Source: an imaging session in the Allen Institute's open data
# Fast motion quiets most inhibitory neurons in one patch of mouse visual cortex

A stronger stimulus is usually expected to recruit more inhibition. In this patch of primary visual cortex, most inhibitory neurons did the opposite. As a population they were about as active in front of a blank grey screen as in front of faint gratings, and bold stripes sweeping quickly across the screen turned three quarters of them down. A small minority responded to those stripes, most of them only after about a second. On a much shorter timescale, nearly all the cells shared sudden dips in activity, which sometimes repeated at about 4 Hz.

## The cells and the experiment

Cortical inhibition comes from several families of neurons. From other work, parvalbumin (PV) cells inhibit the cell bodies of excitatory neurons, and somatostatin (SST) cells inhibit their dendrites. VIP cells mainly inhibit SST cells, which inhibit them in return. In this seven-month-old female mouse, the calcium indicator jGCaMP8s was targeted to inhibitory neurons as a whole. The families were therefore seen side by side, but no cell's family is known.

Two fields, each 400 µm wide, were imaged together at 43 frames per second for about an hour. One lay 185 µm deep, in layer 2/3, and gave 45 usable cells. The other lay 305 µm deep, probably near the top of layer 4, and gave 52. The neuropil, the mesh of fibres between cell bodies, is here also a readout of inhibitory cells. Activity is given as percent ΔF/F, the change in fluorescence relative to a cell's baseline.

The mouse had no task and ran on a disc 41% of the time. It saw 1,091 gratings drifting in eight directions, each for 2 s with 1 s of grey between. Some blocks varied contrast from 5 to 80% at a drift rate of 1 Hz. Others varied drift rate from 1 to 15 Hz at 80% contrast. Six minutes of grey divided the session in half. Below, "faint" means 5–10% contrast, "strong" means 80%, "slow" means 1 Hz and "fast" means 8–15 Hz, or 200–375 degrees per second. Stripe width never changed, so speed cannot be separated from flicker rate.

The logged stimulus times ran 20 s early, and the grating settings were stored only as numbered conditions. Both were recovered with the help of the responses, so direction labels and exact latencies are the least certain quantities. Once aligned, all 97 cells distinguished among the gratings better than chance.

## Fast gratings turn most of the cells down

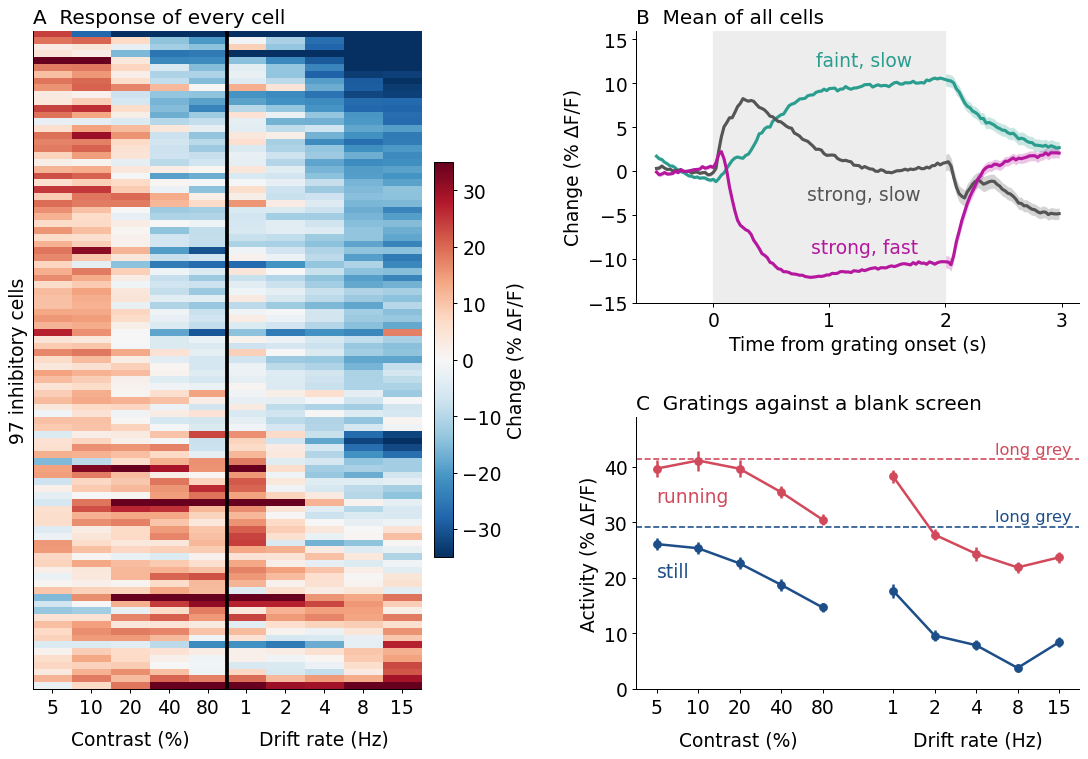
*A: each row is a cell, ordered by the first half of the session and shown for the second. B: mean time course, with the grating shaded. C: mean activity during gratings, compared with the long grey period (dashed).*

Fast gratings lowered activity in 74 of the 97 cells and raised it in 16. The population's mean response was +3% at 1 Hz, −5% at 2 Hz, −8% at 4 Hz and −12% at 8 Hz, and stayed near that level at 15 Hz. The rise at 1 Hz depended on running: in the still mouse, even that grating lowered activity by 3% after a brief initial rise. With fast gratings, the suppressed cells gave a small blip at onset, then completed half their fall within 0.37 s. They stayed low until the grating ended and recovered halfway in 0.21 s.

The population fell on 90% of the 214 fast trials, and on all 67 in which the mouse stood still. Running weakened the suppression, but 58 cells still showed it. The fall was not just the fading of the previous response, because 62 cells were lower than on trials in which the grating was omitted. It appeared in both halves of the session, and 68 cells kept it when the surrounding neuropil signal was subtracted in full.

The cells may be losing excitation. Mouse visual cortex is known to behave as an inhibition-stabilized network, in which inhibitory firing depends heavily on local excitatory firing (Sanzeni et al., 2020, eLife). If fast, high-contrast motion quiets the local excitatory cells, their inhibitory partners should follow. Alternatively, other inhibitory cells could be doing the suppressing. Excitatory cells were not imaged, so both explanations remain open.

## A blank screen keeps the population about as active as faint gratings do

Faint gratings looked like excellent stimuli. They raised 84 cells above the grey level just before them, by 9% on average across the population. Yet this mostly restored the level that the cells held when left alone. In the still mouse, mean activity was 29% during the long grey period, 26% during faint gratings, 16% during strong slow ones and 6% during fast ones. In the running mouse the same figures were 41, 40, 34 and 23%. With the mouse still, 45 cells were more active on long grey than at any contrast or drift rate, averaged over directions.

Grey was not a ceiling, however. Given their own best grating and direction, 46 cells rose significantly above their long-grey level. The session's first ten gratings also lifted the population about 20% above the blank screen that preceded them.

Faint gratings did provide real drive: 42 cells were more active during them than during omitted gratings in the same blocks, and none was less active. The likely reading is that a sustained stream of gratings holds the population below its resting level for seconds, and that a faint grating lifts it back. There was only one long grey period, and arousal may have differed during it.

This activity was dense. A typical cell had a lifetime sparseness of 0.27, on a scale where 0 means equal activity for all gratings and 1 means activity for only one. Its busiest tenth of trials held only about a third of its inferred calcium events. Cells that are active so much of the time can signal by decreasing as readily as by increasing.

## Cells that prefer high contrast lie mostly deeper

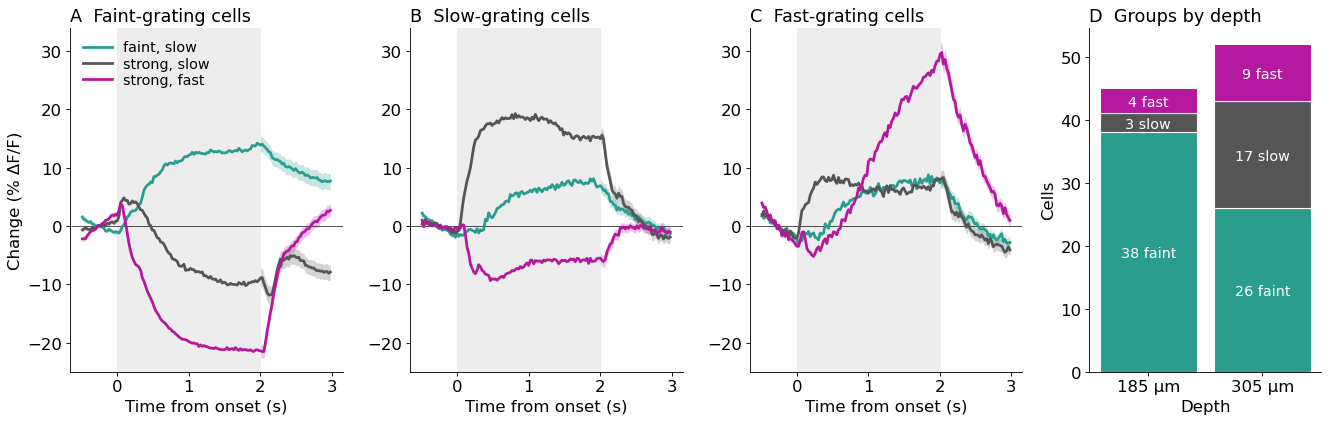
*A–C: cells grouped by their preferred grating in the first half of the session, with responses from the second half. D: group sizes at each depth, from the whole session.*

Sorted by the kind of grating that raised them most late in the trial, 64 were faint-grating cells, 20 were slow-grating cells that needed higher contrast, and 13 were fast-grating cells. The two halves of the session gave the same assignment for 89% of cells, against 49% expected by chance. These are descriptive groups. The separation of the faint-grating cells from the rest was stable, whereas the fast group shrank to seven if earlier activity was included.

At 185 µm, only 2 of 45 cells responded significantly more to strong than to faint slow gratings. At 305 µm, 19 of 52 did. The same strong grating therefore lowered mean activity by 7% in the upper field and raised it by 6% in the lower one, just 120 µm away. The neuropil preferred faint gratings at both depths and masks this difference. With equal neuropil correction in both fields the counts were 2 and 16, but without any correction they were only 2 and 5.

The slow-grating cells depended sharply on drift rate. They responded with 23% at 1 Hz, 10% at 2 Hz and 2% at 4 Hz, and 12 of the 20 were suppressed by fast gratings.

The faint-grating cells fluctuated together. After allowing for stimulus and running, their trial-to-trial correlation averaged 0.36 with each other but 0.09 with slow-grating cells. The same pattern held on grey in the still mouse (0.21 against 0.05), though only after neuropil correction. This suggests a common input that does not need a visual stimulus.

Millman et al. (2020, eLife) used similar 1 Hz gratings in genetically identified cells. Layer 2/3 VIP cells preferred faint front-to-back motion and were often suppressed by high contrast, whereas layer 4 SST cells preferred high contrast. The first two groups here plausibly include those families. But the faint-grating group holds two thirds of the sample, far more than the usual share of VIP cells, so it probably includes PV or other cells too. As a whole it responded only slightly more to the presumed front-to-back directions than to their opposites (15% against 11%), and no more in the still mouse. Within it, 14 cells significantly preferred front-to-back motion, as VIP cells would, and none the reverse.

## A minority responds to fast motion about a second late

The 13 fast-grating cells responded most, as a group, at the highest rate tested. In the last half second of a grating they were up by 6% at 1 Hz, 11% at 4 Hz, 21% at 8 Hz and 31% at 15 Hz. Three responded promptly. The other ten took 0.9 to 1.5 s to reach half their peak. Eight of the 13 first dropped below their starting level, partly because their previous response was still fading. The group's mean was still climbing when the grating ended. Running doubled the 15 Hz response, from 20% to 42%, and the three late cells in the upper field barely responded without it.

A sluggish indicator cannot be the whole explanation, because most of the same cells reached half their peak in about a quarter of a second when the grating was slow. Cells picked from one half of the session showed the same late rise in the other half. Nine of the 13 showed it without neuropil correction. Across the whole population, fast gratings had raised only 3 cells early in the trial (0.2–0.6 s), but 19 by the end.

The balance among inhibitory cells thus keeps shifting during an unchanging stimulus. Responses that grow over seconds have been described in VIP cells, PV cells and a subset of SST cells (Heintz et al., 2022, Nature Communications), so the delay does not identify a family. One guess is that these cells receive excitatory synapses that strengthen with repeated use. Another is that they are gradually released as their neighbours fall quiet. Most of them rise too late to start the general suppression.

## Nearly all the cells share brief dips that can repeat at 4 Hz

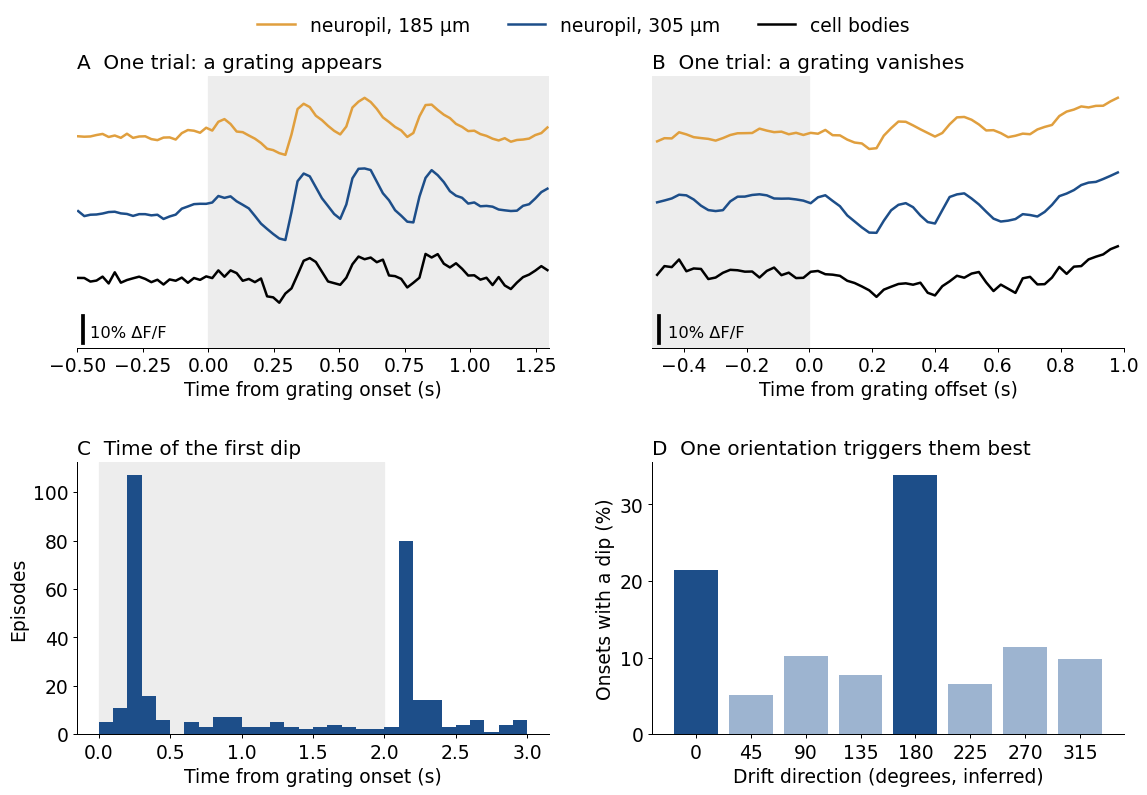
*A, B: two of the clearest repeating episodes, with the grating shaded. C: timing of episodes within the grating cycle. D: how often each drift direction triggered a dip at onset.*

On single trials, the neuropil at both depths sometimes dropped and snapped back together. There were 340 episodes in which it fell by at least 5% and recovered within about a quarter of a second. Most were single dips, but 52 contained two to seven. Successive dips came a median of 0.23 s apart, or 4.3 Hz, with little dependence on the grating's drift rate. The neuropil dipped further in the deeper field (9% against 6%), where its fluctuations were generally larger. Averaged over episodes, 94 of the 97 cell bodies dipped with it and none moved the opposite way. Sixty-five still dipped after full neuropil subtraction.

Changes on the screen were the main trigger. Of all episodes, 145 came just after a grating appeared, typically at 0.25 s, and 118 just after one vanished, typically at 0.18 s. During grating blocks they occurred 9.3 times a minute when the mouse was still and 2.4 times when it ran. On long grey, the still mouse had only 1.4 a minute.

The triggers were unexpectedly specific. One pair of opposite directions, presumably vertical bars, produced a dip at 28% of onsets, against 8% for the other directions. In the still mouse the figures were 49% and 14%. Among slow gratings, 10% contrast triggered onset dips more often than 80% (22 of 107 trials against 6 of 109), but strong gratings at 4–15 Hz were also effective (17% of trials). Offset dips followed 31% of strong slow gratings but only 2% of faint ones. They followed just 1% of fast gratings, although the cells may then have been too quiet to dip further.

Brain movement is an unlikely cause. The dips favoured stillness, depended on grating orientation, and were only half as deep in the brightest cell bodies as in the neuropil around them, unlike a uniform dimming of the image.

They resemble the visually evoked rhythm of about 5 Hz known from electrical recordings in mouse visual cortex, which grows with stimulus familiarity (Gao, Lim and Chubykin, 2021, Journal of Neuroscience). Here the rate in the still mouse rose from 6.2 to 11.4 a minute between the two halves, which could reflect either familiarity or declining alertness. Because cells with opposite visual preferences dip together, the likeliest mechanism is a brief loss of shared excitation followed by a rebound, perhaps involving the thalamus. The orientation bias could be true orientation tuning. It could also reflect where the bright and dark bars first land in this patch's part of the visual field.

## What running does to a cell depends on the screen

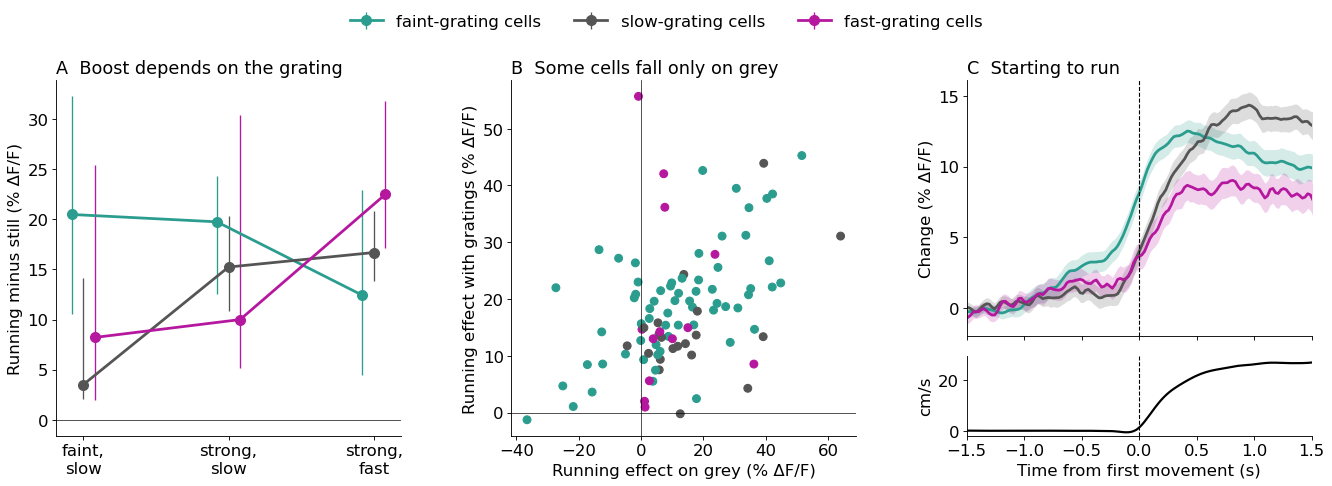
*A: median effect of running in each group, with the middle half of cells marked. B: each cell's running effect on grey and with gratings. C: activity around 123 starts from rest, with average visual responses removed; zero is the start of the run.*

Averaged over matched gratings, running raised 89 of the 97 cells and significantly lowered none. The median increase was 17%, larger than the population's mean response to any contrast or drift rate. The boost was not a fixed amount for each cell. Slow-grating cells gained about 4% from running during faint gratings and 15–17% during strong ones, but also 12% on grey, so their boost did not simply grow with visual drive. Fast-grating cells gained 8% during faint gratings and 22% during fast ones. Faint-grating cells went the other way, gaining 20% during faint gratings and 12% during fast ones.

On the grey screen, running raised 59 cells and lowered nine, all nine of them faint-grating cells. They fell by a median of 17% and did so in both halves of the grey period. With gratings they rose by a median of 8%, although three still fell during fast ones. The grey period held only 79 s of running, so the exact count is uncertain.

In other work, running in front of a grey screen raised most SST and VIP cells but lowered many superficial PV cells, while on average it increased visual responses in every family (Dipoppa et al., 2018, Neuron). The nine might therefore be PV cells. A plausible mechanism is that running brings both extra excitation and extra inhibition from other interneurons, and that visual input decides which dominates in a given cell.

## Faint-grating cells rise before the mouse starts to run

Across 123 starts from rest, the faint-grating cells were already up by 3% between 0.6 and 0.3 s before the run began. The disc often rocked slightly before a run, and timed from its first millimetre of movement this early rise was 2%. In the last 0.4 to 0.1 s before the run, most faint-grating cells were significantly raised, against 6 of the 20 slow-grating cells. The slow-grating group had by then risen less than half as much.

The faint-grating cells reached half their rise at about the moment the disc began to turn. The slow-grating cells followed 0.23 s later (95% interval 0.16–0.33 s), roughly in step with speed. The lead remained in the 70 starts preceded by the most complete stillness, and no comparable rise occurred at random moments of rest. The groups were defined by vision alone, so their visual preferences predicted their timing around movement.

The early cells probably receive an arousal or movement-preparation signal, such as the cholinergic input known to excite VIP cells. The later cells may follow the resulting change in local activity. Pupil and face movements were not available, and either could precede the first step.

## What this session suggests

In this one mouse, the upper layers held a large, continuously active pool of inhibitory cells. That pool rose ahead of running and fell when visual motion became strong and fast. Strong slow gratings recruited a smaller, mostly deeper set, and sustained fast motion gradually recruited a third, especially during running. Calcium in cell bodies does not measure the inhibition that other neurons receive, and a drop in cells that inhibit other interneurons could even increase it. The session does show that stronger, faster stimulation changed which inhibitory cells were active while lowering their average activity. Identifying the late, fast-grating cells and recording excitatory neurons under the same gratings would best test why.

